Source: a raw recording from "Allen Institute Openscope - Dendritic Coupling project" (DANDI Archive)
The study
The authors use a dual-beam two-photon mesoscope to record two depths of a visual cortical area at once in awake, head-fixed mice free to run on a wheel, to test ideas about predictive coding. Mice were habituated to Gabor sequences and natural movies, whose patterns were violated in later sessions.

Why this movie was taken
It is one of many recordings, not chosen for its content. Female mouse 621603 (Rbp4-Cre;Camk2a-tTA;Ai93, 171 days), lateromedial visual area; GCaMP6f in layer 5 pyramidal neurons brightens as calcium rises with activity. Left: nominal 35 µm, aimed at apical dendrites. Right: nominal 340 µm, aimed at cell bodies. Bright cells can ghost at the same spot in the other panel (crosstalk). Contrast is fixed but separate, with a much narrower intensity range on the left, so brightness cannot be compared between panels. Motion-corrected and denoised by the authors; three raw frames (10.7 Hz) averaged per frame, about 0.28 s; 0 to 44.41 s. Scale not recorded; view may be rotated or mirrored. Screen: 'Touch of Evil' reversed 0.7-9.7 s; 'flower' forward 10.7-19.7 s; 'Touch of Evil' forward 20.7-29.8 s; 'worms' forward then reversed 30.8-39.8 s; 'Touch of Evil' forward then reversed from 40.8 s, cut off at clip end; blanks between. Mean running speed 0 cm/s throughout.

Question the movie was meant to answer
Does coupling between apical dendrites and cell bodies depend on how well visual input matches predictions?

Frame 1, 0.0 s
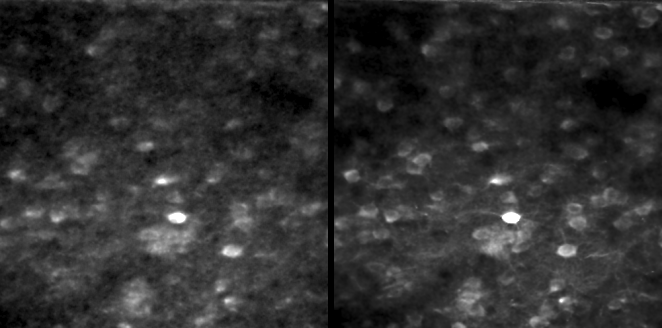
Layer 5 pyramidal neurons carry much of the cortex's output, and each reads two streams of input: basal dendrites near the soma receive mostly local and feedforward drive, while the apical tuft near the pia receives much of the feedback from higher areas. In other work, coincident drive to both can trigger dendritic calcium spikes and burst firing, so tuft-soma coupling is a candidate mechanism for comparing prediction with visual input. This recording follows GCaMP6f at both depths as familiar movies play forward or reversed.

At this moment the mouse is stationary and the screen blank, and most somata in the deep plane appear to be near baseline, seen as dim rings because the sensor is largely kept out of the nucleus. One soma is far brighter, filled to its centre, with thin neurites leaving it. It may be firing, or it may be a strong expresser whose sensor has entered the nucleus; later frames should help separate these. Hazy clusters nearby are probably overlapping, out-of-focus somata and neuropil, and the dark patches probably vessels.

The superficial plane shows no clear tuft branches. Its soma-shaped spots match the deep cells position for position, so they are mostly crosstalk and not dendritic activity.

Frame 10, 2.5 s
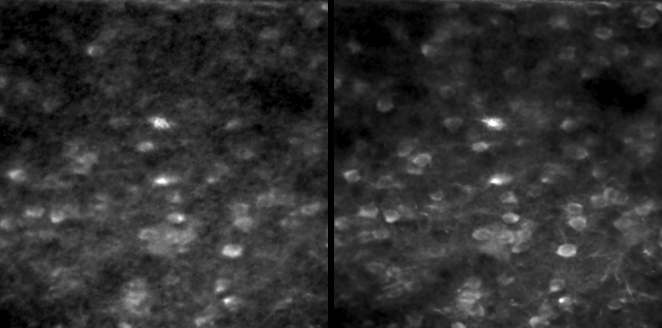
The brightest soma was firing at the start. Its calcium fell steadily over about 2 s until the cell became a dim ring with a darker centre, and its neurites faded with it. This argues against strong expression as the main cause and fits clearance after a burst that ended before the movie began at 0.7 s. By contrast, the bright soma near it and the elongated one hold nearly steady, so high baseline sensor or sustained activity could explain them.

As reversed 'Touch of Evil' starts, the diffuse signal between bright cells, probably neuropil and out-of-focus somata, rises over most of the deep plane, peaks near 1.1 s and subsides by about 2 s. The timing fits a weak shared onset response, though one trial cannot exclude chance. Individual somata still respond sparsely and out of step: a small soma brightens at 0.8 s, another flares at 1.7 s and is nearly back to baseline by 2.2 s, then a different cell rises and is still bright. A branching process also brightens without an obvious active soma nearby, so its parent cell probably lies out of plane.

The superficial panel repeats the somatic changes in place, as expected from crosstalk, so tuft-soma coupling cannot be read from them.

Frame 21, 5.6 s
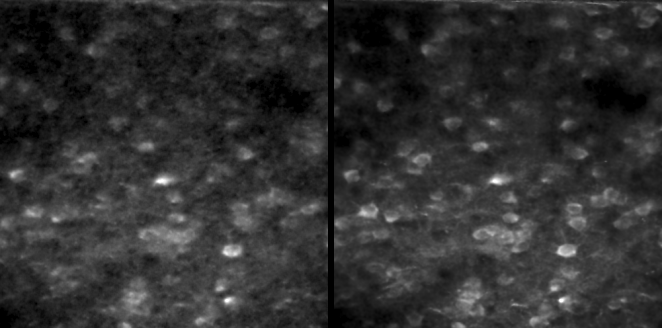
Layer 5 activity stays sparse and passes from cell to cell while the reversed movie plays. The soma that was bright at 2.5 s is close to baseline by 3.1 s, and the branching process has dimmed with it. By then a different soma, at the edge of the field, has flared until its whole body is filled. Most of that signal is gone by 3.6 s and nearly all by 4.5 s. Such a fast fall suggests a brief burst followed by calcium extrusion and buffering, shorter than the activity behind the first cell's 2 s decline.

No other strong somatic event is visible until 5.6 s, when another soma and its short proximal processes brighten modestly and the 2.5 s cell may be starting to rise again. Staggered responses could reflect selectivity for different moments of the movie or spontaneous firing; repeats would be needed to decide.

The two steadily bright somata still do not fluctuate, which favours high baseline sensor. The edge cell's flare also appears at the same spot in the superficial plane, again as crosstalk.

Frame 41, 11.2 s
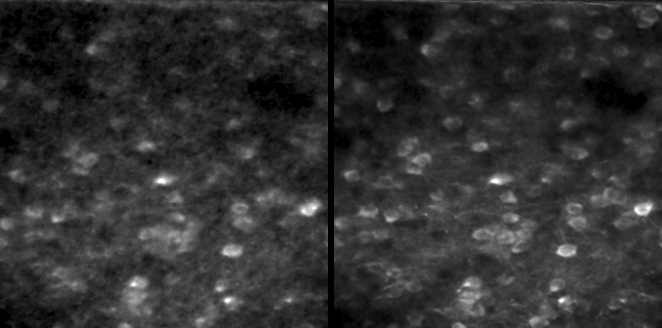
Layer 5 firing stays sparse through the rest of the reversed movie, though some cells fire repeatedly, and several become active soon after 'flower' begins. One soma and a cell at the field edge rise together near 6.1 s, when a cell wedged into the central cluster also brightens. The edge cell fades within about a second. The first soma stays high and fills to its centre by 7.5 s, just as a distant soma flares and fades by 8.4 s. It then drops sharply but rises weakly again near 8.9 s, so some spiking probably continued and clearance alone does not explain its slow decline.

Activity is low at 9.2 s. In the blank, the wedged cluster cell flares again at 10.1 s and is falling by 10.3 s, so firing does not need a movie on the screen.

By 11.2 s, about 0.5 s into 'flower', one soma has a strongly lit rim around a darker nucleus, a few others are moderately brighter, and the diffuse signal between cells has risen across the deep plane. This supports a weak shared onset response, perhaps to the change in scene, but most somata do not join, and one trial cannot exclude coincidence. The superficial matches again look like crosstalk.

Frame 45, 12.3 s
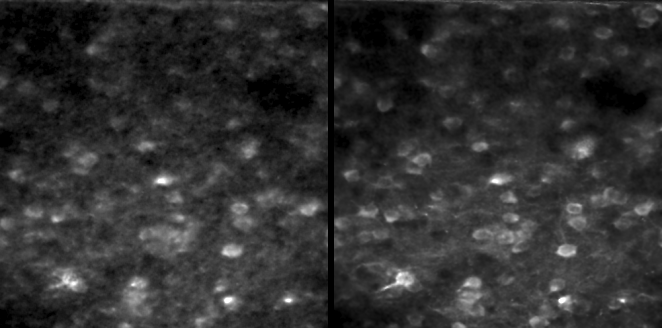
Layer 5 firing during early 'flower' runs as a relay between single somata, on top of a diffuse signal that rose near movie onset and stays raised. The two are compatible: a broad drive could lift many cells weakly while only a few burst, each at its own time. The rim-lit soma from 11.2 s stays bright at 11.5 s and drops by 11.7 s. Meanwhile a soma in another cluster fills to its centre within one frame at 11.5 s, holds through 11.7 s and is nearly back to baseline by 12.3 s, so its modest brightening at 11.2 s was probably the start of this burst. The soma with a compact bright core brightens briefly at 12.0 s.

By 12.3 s a third neuron flares abruptly together with its proximal dendrite, which was already faintly visible. The overlapping ring-shaped neighbour remains dim, so this is one cell's activity, probably with spikes spreading back into the dendrite. A hazier soma elsewhere, likely partly out of focus, rises from 12.0 s.

Most other somata do not change. Such timing could reflect tuning to successive scene features or chance. The superficial panel repeats even the third cell's soma and dendrite in place, which again points to crosstalk.

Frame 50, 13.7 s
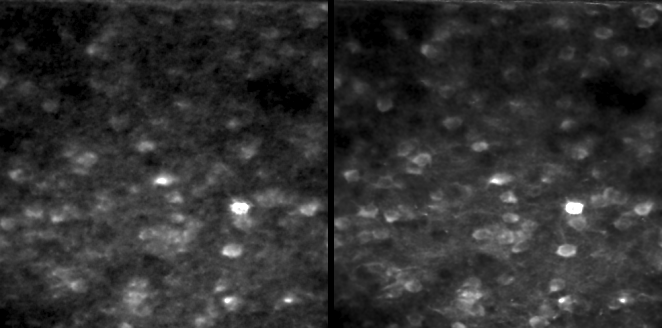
Layer 5 activity passes between two touching cells, then involves several neurons at once. The neuron that flared at 12.3 s is already dimming along with its dendrite by 12.6 s, just as its overlapping neighbour, near baseline until then, fills to its centre. The neighbour stays bright through 12.8 s, is roughly half faded by 13.1 s and mostly faded by 13.4 s. Shared input or a synaptic connection could explain this order, but so could chance. A distant soma brightens at 12.6 s and stays partly lit past 13.7 s, suggesting continued spiking. The soma that was rim-lit early in 'flower' bursts a second time, peaking at 12.8 s and declining gradually, while the hazy soma fades.

At 13.7 s a soma that had been a clear dim ring brightens beyond the display range within one frame, while the cell touching it stays dim. This abrupt onset suggests a strong burst in one neuron. Its centre probably looks filled because of display saturation and glowing cytoplasm above and below the nucleus, not sensor entering the nucleus. The superficial panel mirrors these events, so tuft involvement remains unknown.

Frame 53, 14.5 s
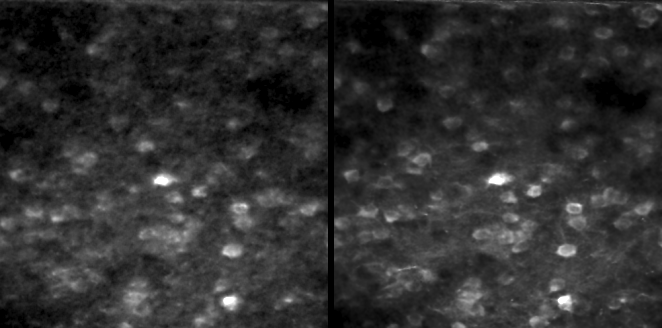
Layer 5 firing keeps passing between neurons as "flower" continues, with each burst short. The soma that saturated at 13.7 s shows its nucleus again by 14.0 s, drops sharply to a rim-lit ring by 14.2 s and is dimmer still at 14.5 s. The dark nucleus returning supports the earlier reading that the sensor stays out of it, and the rapid fall suggests firing stopped or slowed abruptly.

As it falls, a nearby, previously inconspicuous soma brightens at 14.0 s, peaks at 14.2 s and begins to fade. Farther away, a thin process and a soma-like body at its end also light up at 14.2 s, then dim, probably as one cell.

By 14.5 s, a lower soma and the elongated soma brighten together. The elongated cell was earlier described as steady, so high baseline sensor alone cannot explain its signal; it is active now, unless an overlapping neighbour contributes. Most other cells stay unchanged, and the superficial panel repeats the main somatic changes as crosstalk.

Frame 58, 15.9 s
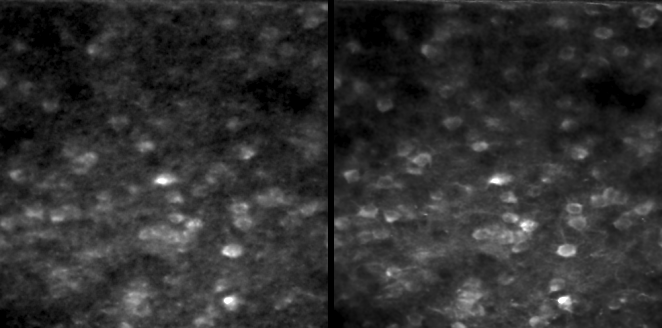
Two layer 5 neurons finish a paired burst, the population goes quiet, and then a different set becomes active. The elongated soma and the distant soma with a compact core stay strongly lit through 14.8 s, and both drop by 15.1 s while their neighbours barely change. Such a selective fall points to spiking ending in both cells at about the same time, through shared input or by chance. Each keeps a small bright core, so elevated baseline sensor or an overlapping cell probably underlies the elongated cell's earlier steady signal, with the burst added on top. The soma that peaked at 14.2 s fades to a faint ring by 15.6 s.

The pairing does not last. After little activity at 15.4 s, the compact-core soma brightens again at 15.6 s without the elongated cell, so the two can fire separately. A cell at the edge of the central cluster begins to rise at the same moment and is clearly bright by 15.9 s, while the somata crowded against it stay dim. A small body elsewhere also brightens modestly. The superficial panel follows the main somatic changes, consistent with crosstalk.

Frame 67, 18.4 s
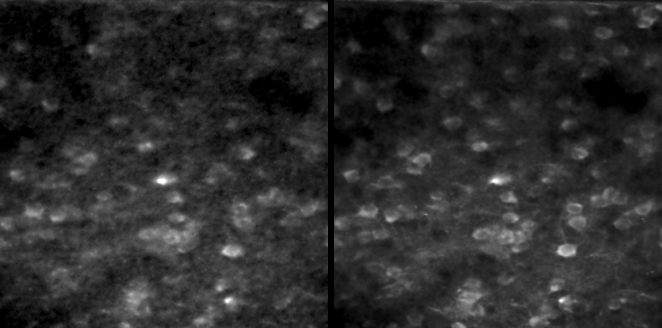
Layer 5 activity makes one more handoff and then falls nearly silent, although 'flower' is still playing. The central-cluster cell that was bright at 15.9 s is back among its dim neighbours by 16.2 s, so its burst was very short. By then a soma has flared from a dim ring, joined by a hazy cell at the field edge that peaks at 16.5 s. These are the same two cells that rose together near 6.1 s during the reversed movie, so they may share an input. Chance remains possible after two events. Both are fainter at 16.8 s and near baseline by 17.3 s, consistent with brief spiking followed by calcium clearance. The compact-core soma also dims to the core seen before, which then persists.

From 17.3 to 18.4 s no strong somatic event appears, and by 18.4 s the diffuse signal between cells has dropped across the deep plane. An ongoing movie is therefore not enough to keep this population visibly active. Selective tuning to other scene content, a change in internal state or irregular spontaneous firing would all fit, and sparse spikes may escape detection. The 16.2 s flare repeats in place superficially, again as crosstalk.

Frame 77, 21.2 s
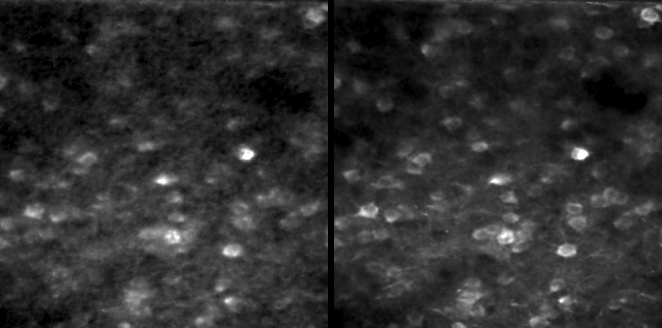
Layer 5 firing stays sparse through the end of 'flower' and the blank, then several separated cells become active around the start of forward 'Touch of Evil'. Before that, a cell in the corner pair brightens at 19.0 s and fades by 19.8 s, when a soma on the opposite side of the field rises briefly. The diffuse signal is at its lowest of the clip so far near 19.8-20.1 s.

The neuron that flared at 7.5 and 16.2 s starts a third strong burst here. Its ring is already slightly brighter in the frame at 20.4 s, during the blank, is clearly lit at 20.7 s and exceeds the display range by 21.2 s, consistent with continued spiking. Because the rise begins before the movie, visual drive from it cannot be the trigger; spontaneous or anticipatory firing could be. This cell has now burst during a reversed movie, a different movie and a blank-to-movie transition, so it is not tied to one scene.

A central-cluster neuron follows at 20.9 s, and by 21.2 s a corner soma and the soma that rose at 19.8 s are bright, while most neighbours stay dim. These later cells could belong to an onset response, and the diffuse signal climbs with them. The superficial panel mirrors the main somatic flares in place, so it still says nothing about the tufts.

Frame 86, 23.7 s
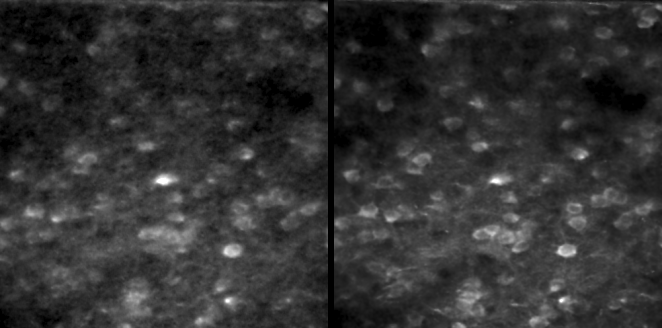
Layer 5 firing near the start of forward 'Touch of Evil' culminates at 21.8 s, when about six separated cells rise within one frame and the diffuse signal peaks across the deep plane. Coming about 1.1 s into the movie, this is the broadest recruitment yet and would fit a slow onset or early-scene response, though one trial cannot exclude chance. The central-cluster neuron has dropped back by then, while the cell wedged beside it, which had also flared at 6.1 and 10.1 s, fills beyond the display range, including a short tapering process, probably the base of a dendrite. Its calcium is still high at 22.1 s, falls through 22.6 s and is near baseline by 22.9 s, suggesting a short, strong burst. A distant soma flares at 21.8 s and fades within about 0.5 s, and the hazy edge cell that fired at 6.1 and 16.5 s rises as well.

The neuron that saturated at 21.2 s declines more gradually, reaching a dim ring by 22.9 s, then brightens again near 23.5-23.7 s, as the wedged cell also does. So activity thins out after the first two seconds but does not stop. The superficial panel repeats the main flares, consistent with crosstalk.

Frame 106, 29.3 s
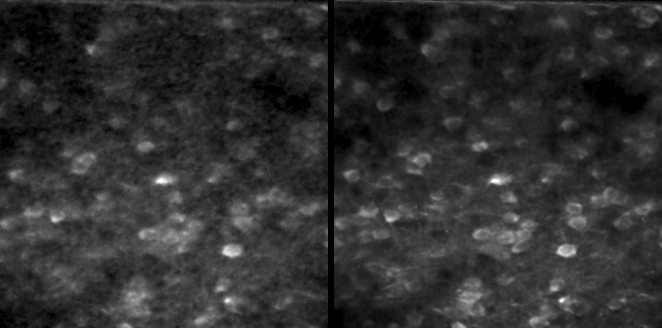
A group of layer 5 neurons that fired in 'flower' fires together again, now in forward 'Touch of Evil'. At 24.0 s the elongated neuron bursts beyond the display range, the ring-shaped cell near it lights, and a thin process with a hazy soma-like body well away from both brightens in the same frame. The same three elements were active within about 0.3 s of each other at 14.2-14.5 s. Repetition under a different movie favours shared input over tuning to one scene, but two events are few. The diffuse signal peaks with them. The process fades within about 0.5 s, the ring-shaped cell by about 25 s and the elongated cell more slowly.

Activity is then low until 27.1 s, when the large, steadily bright soma brightens sharply while the diffuse signal rises again. That soma therefore spikes on top of its high baseline. Two small cells are active at 28.5 s and have faded by 29.3 s, when only weak rises remain.

The diffuse rises at 24.0 and 27.1 s come without any listed change on the screen and are nearly as large as those near movie onsets, so such a rise alone does not prove an onset response. No activity clearly belonging to the tufts is visible.

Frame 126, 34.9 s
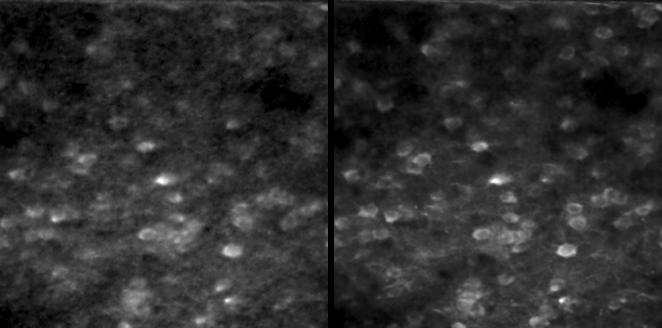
Layer 5 firing continues without a movie, then passes between separated cells as 'worms' plays. In the blank at 29.9-30.2 s one soma lights strongly, and a distant hazy one, probably out of focus, follows. The first is much dimmer by 31.3 s, while the hazy cell fades more slowly. These bursts could be spontaneous or an offset response to the preceding movie, so firing near movie boundaries need not be an onset response.

About 0.8 s into 'worms', at 31.6 s, a field-edge soma peaks, the soma from the blank fires again, and the diffuse signal rises over much of the deep plane. This resembles the activity soon after the three earlier movie starts, so a weak onset response is plausible. A hazy cell follows at 32.1 s, then a cluster-edge soma saturates at 32.7 s and is fading by 33.0 s. At 33.5-33.8 s the soma above the elongated cell bursts strongly, with the hazy cell flaring again, and at 34.1 s a neuron on the cluster's opposite side has a strongly lit rim around its nucleus. All have dimmed by 34.9 s, and the diffuse signal has fallen. Strong single-cell bursts thus continue 2-3 s into 'worms', after the early rise has subsided. Superficial matches again look like crosstalk.

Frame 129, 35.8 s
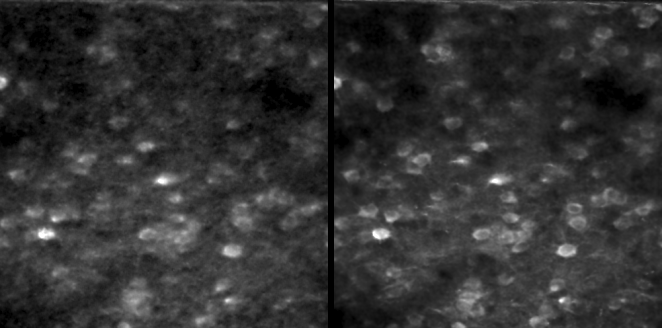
Layer 5 activity recruits several separated neurons near the midpoint of 'worms', around when the movie probably switches from forward to reversed. One dim ring begins to brighten at 35.2 s, exceeds the display range by 35.5 s and stays there at 35.8 s, suggesting sustained spiking. A cell touching a hazier soma brightens at 35.5 s. A spindle-shaped body starts rising weakly then and is clear by 35.8 s, when an edge soma flares within one frame. The diffuse signal between cells also climbs from 35.5 s and at 35.8 s is as high as after most movie starts.

If playback reverses exactly halfway, at about 35.3 s, the diffuse rise and the later cells could be responding to the change in motion or a violated expectation. The first soma's rise is probably too early for that, given visual latency and sensor rise time. Similar diffuse rises at 24.0 and 27.1 s came without a listed change, so scene selectivity or spontaneous activity would also fit, and one trial cannot separate them. The superficial panel repeats the main flares in place, consistent with crosstalk, so tuft-soma coupling at this possible mismatch remains unreadable.

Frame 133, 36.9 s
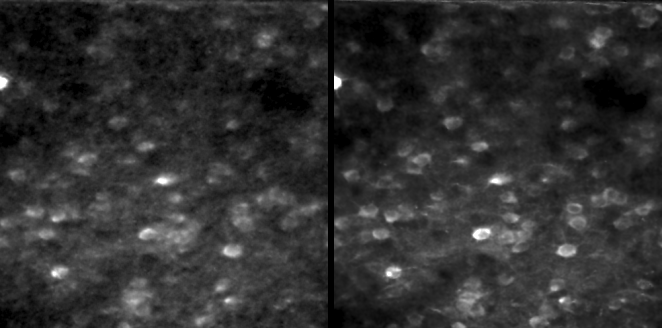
Layer 5 activity changes hands during what is probably reversed "worms", with one group of neurons falling as another rises. The soma that exceeded the display range at 35.8 s stays high with modest fluctuations through 36.6 s, then drops to a dim ring by 36.9 s. This suggests spiking continued for about a second and then stopped or slowed abruptly. The spindle-shaped body peaks near 36.3 s and fades, as does the cell touching the hazier soma.

A lower soma with a compact bright spot and a neuron in a distant pair start rising at 36.6 s and are clearly brighter by 36.9 s. The cluster-edge neuron jumps within one frame at 36.9 s, its rim lit around a dark nucleus, and the field-edge soma surges again. If playback reversed near 35.3 s, these late rises are too slow for a simple response to the switch. Tuning to later scene content, delayed recurrent input or chance would fit better. The superficial panel mirrors these changes in place, consistent with crosstalk.

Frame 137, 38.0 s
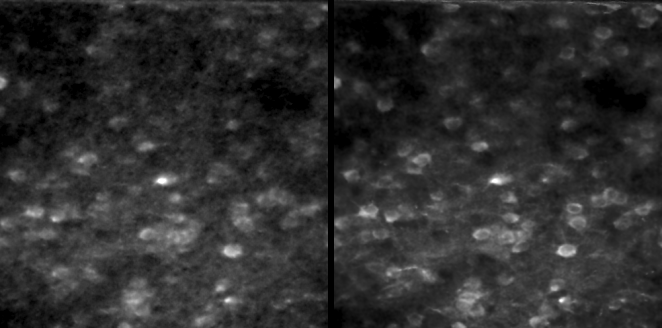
Most of the layer 5 neurons active at 36.9 s now stop or slow their firing, leaving little somatic activity although 'worms' is still playing. The cluster-edge neuron is already dimmer at 37.1 s and a faint ring by 37.4 s, so its burst was short. The soma with the compact spot and the neuron in the distant pair fade over the same period. The field-edge soma stays beyond the display range through 37.1 s and then declines gradually to 38.0 s, consistent with a larger calcium load or some continued spiking.

Against this decline, an angular soma brightens modestly at 37.7 s and begins to dim. By 38.0 s a thin process beside the faded soma lights up with the hazy body at its end. It is the same process and body that were active at 14.2 and 24.0 s, so they probably belong to one cell lying partly out of focus. This time the elongated neuron and its ring-shaped neighbour stay silent, so the process can be active without them and any shared drive is not obligatory. A local dendritic event is possible but cannot be separated from spikes in that hazy soma. Superficially it is only a faint match, probably crosstalk rather than tuft activity.

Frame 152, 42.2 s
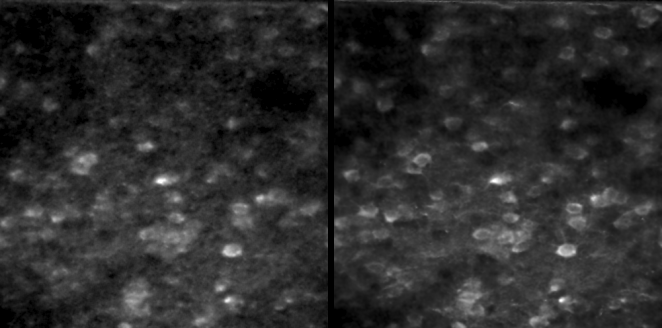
Layer 5 firing subsides as 'worms' ends, and a few cells become active again around the start of forward 'Touch of Evil'. The branching process is already faint by 38.5 s, so its calcium rise was brief, and the field-edge soma finishes its decline. Only small, local brightenings appear at 39.4 s, and the population is quiet in the blank at 40.2 s.

At 40.5 s, still in the blank, the upper soma of a touching pair begins to brighten. It is strongly lit at 40.8 s while its partner stays dim, drops sharply by 41.3 s and is near baseline by 42.2 s, suggesting a short burst. Because the rise starts before the movie, it was probably spontaneous or anticipatory. Unlike the four earlier movie starts, this one brings no clear rise in the diffuse signal, so any onset response is not reliable from trial to trial. The angular soma below the elongated cell, modestly brighter at 41.3 s, is late enough to be onset-driven. By 42.2 s it has dimmed, while a cell at the edge of another cluster and a distant thin process brighten.

The superficial panel repeats the main somatic flare in place, again consistent with crosstalk.

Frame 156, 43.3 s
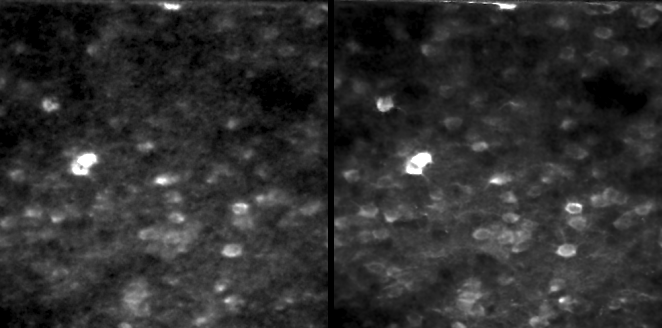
Several layer 5 neurons start firing almost together about 2 s into forward 'Touch of Evil', replacing the weaker activity at 42.2 s, whose cluster-edge cell peaks at 42.5 s and fades. In the touching pair whose upper soma fired at 40.8 s, the lower soma and its thin dendrite give a moderate, brief rise at 42.5-42.7 s and dim slightly as the upper soma jumps beyond the display range at 43.0 s. The lower then joins it at 43.3 s, its nucleus still dark. Lower, upper, then both: this alternation favours shared input or chance over a simple one-way drive. The pair is a different one from the overlapping cells of 12.3-12.6 s. The ring-shaped soma that saturated at 13.7 s also lights at 43.0 s, while an isolated cell and one at the field edge begin rising and are strongly lit by 43.3 s.

No comparable recruitment was seen around 22.9 s, the equivalent moment of the earlier forward showing if playback was identical. Fixed scene tuning alone is therefore less likely; an internal state change or irregular firing could contribute. Running did not change. Superficial matches again look like crosstalk.

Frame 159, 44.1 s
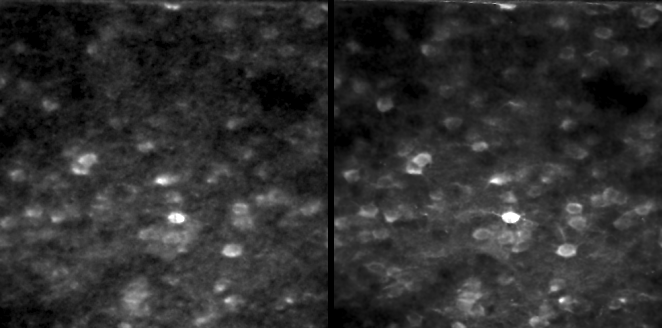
Layer 5 activity hands over again: the neurons recruited at 43.0-43.3 s slow or stop firing, and a different cell then bursts. In the touching pair, the upper soma, which gave the first strong burst, also falls first, its nucleus visible by 43.6 s while the lower one stays near its peak. Both are much dimmer by 44.1 s, consistent with two strong, brief bursts slightly offset in time. The isolated, ring-shaped and edge cells decline too, so the near-synchronous recruitment was short-lived.

The soma between the elongated cell and the central cluster brightens slightly at 43.9 s, then fills past its nucleus by 44.1 s as beaded neurites light on both sides. The spread probably reflects spikes carried into its dendrites. It occupies the same position as the cell that was firing at 0 s, supporting activity over strong expression. It stayed near baseline in between, so strong bursts in this neuron are about 44 s apart here. The superficial panel copies its soma in place, so this burst does not show tuft coupling.

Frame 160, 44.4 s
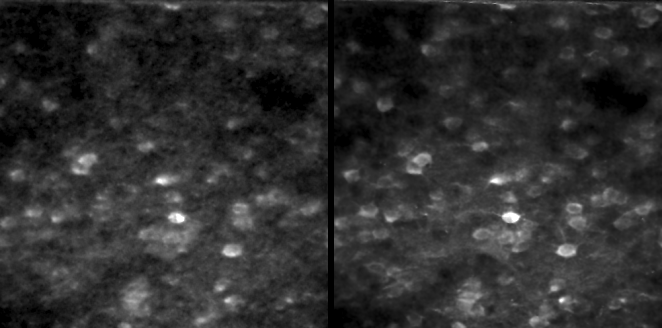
The bursting neuron is already past its peak: its soma still exceeds the display range over part of its area, but the filled region has shrunk and become slightly uneven, while the signal in the neurites on both sides has roughly halved. Calcium usually clears faster from thinner compartments because extrusion scales with surface area, as shown for spines compared with dendrites [PMC2034355], so spiking has probably slowed or stopped, with the soma lagging behind. At 0 s the same cell took about 2 s to clear, so this decline is cut off by the clip's end. The touching pair keeps fading.

Over the whole clip, layer 5 somata fire in brief, staggered bursts, during movies and blanks alike, while the mouse stays still. Several cells burst repeatedly under different movies, and some pairs or groups recur together. Without repeats, scene tuning, expectation and spontaneous firing cannot be separated. The superficial panel still mainly copies the somata, so this clip leaves the tuft-soma coupling question open.

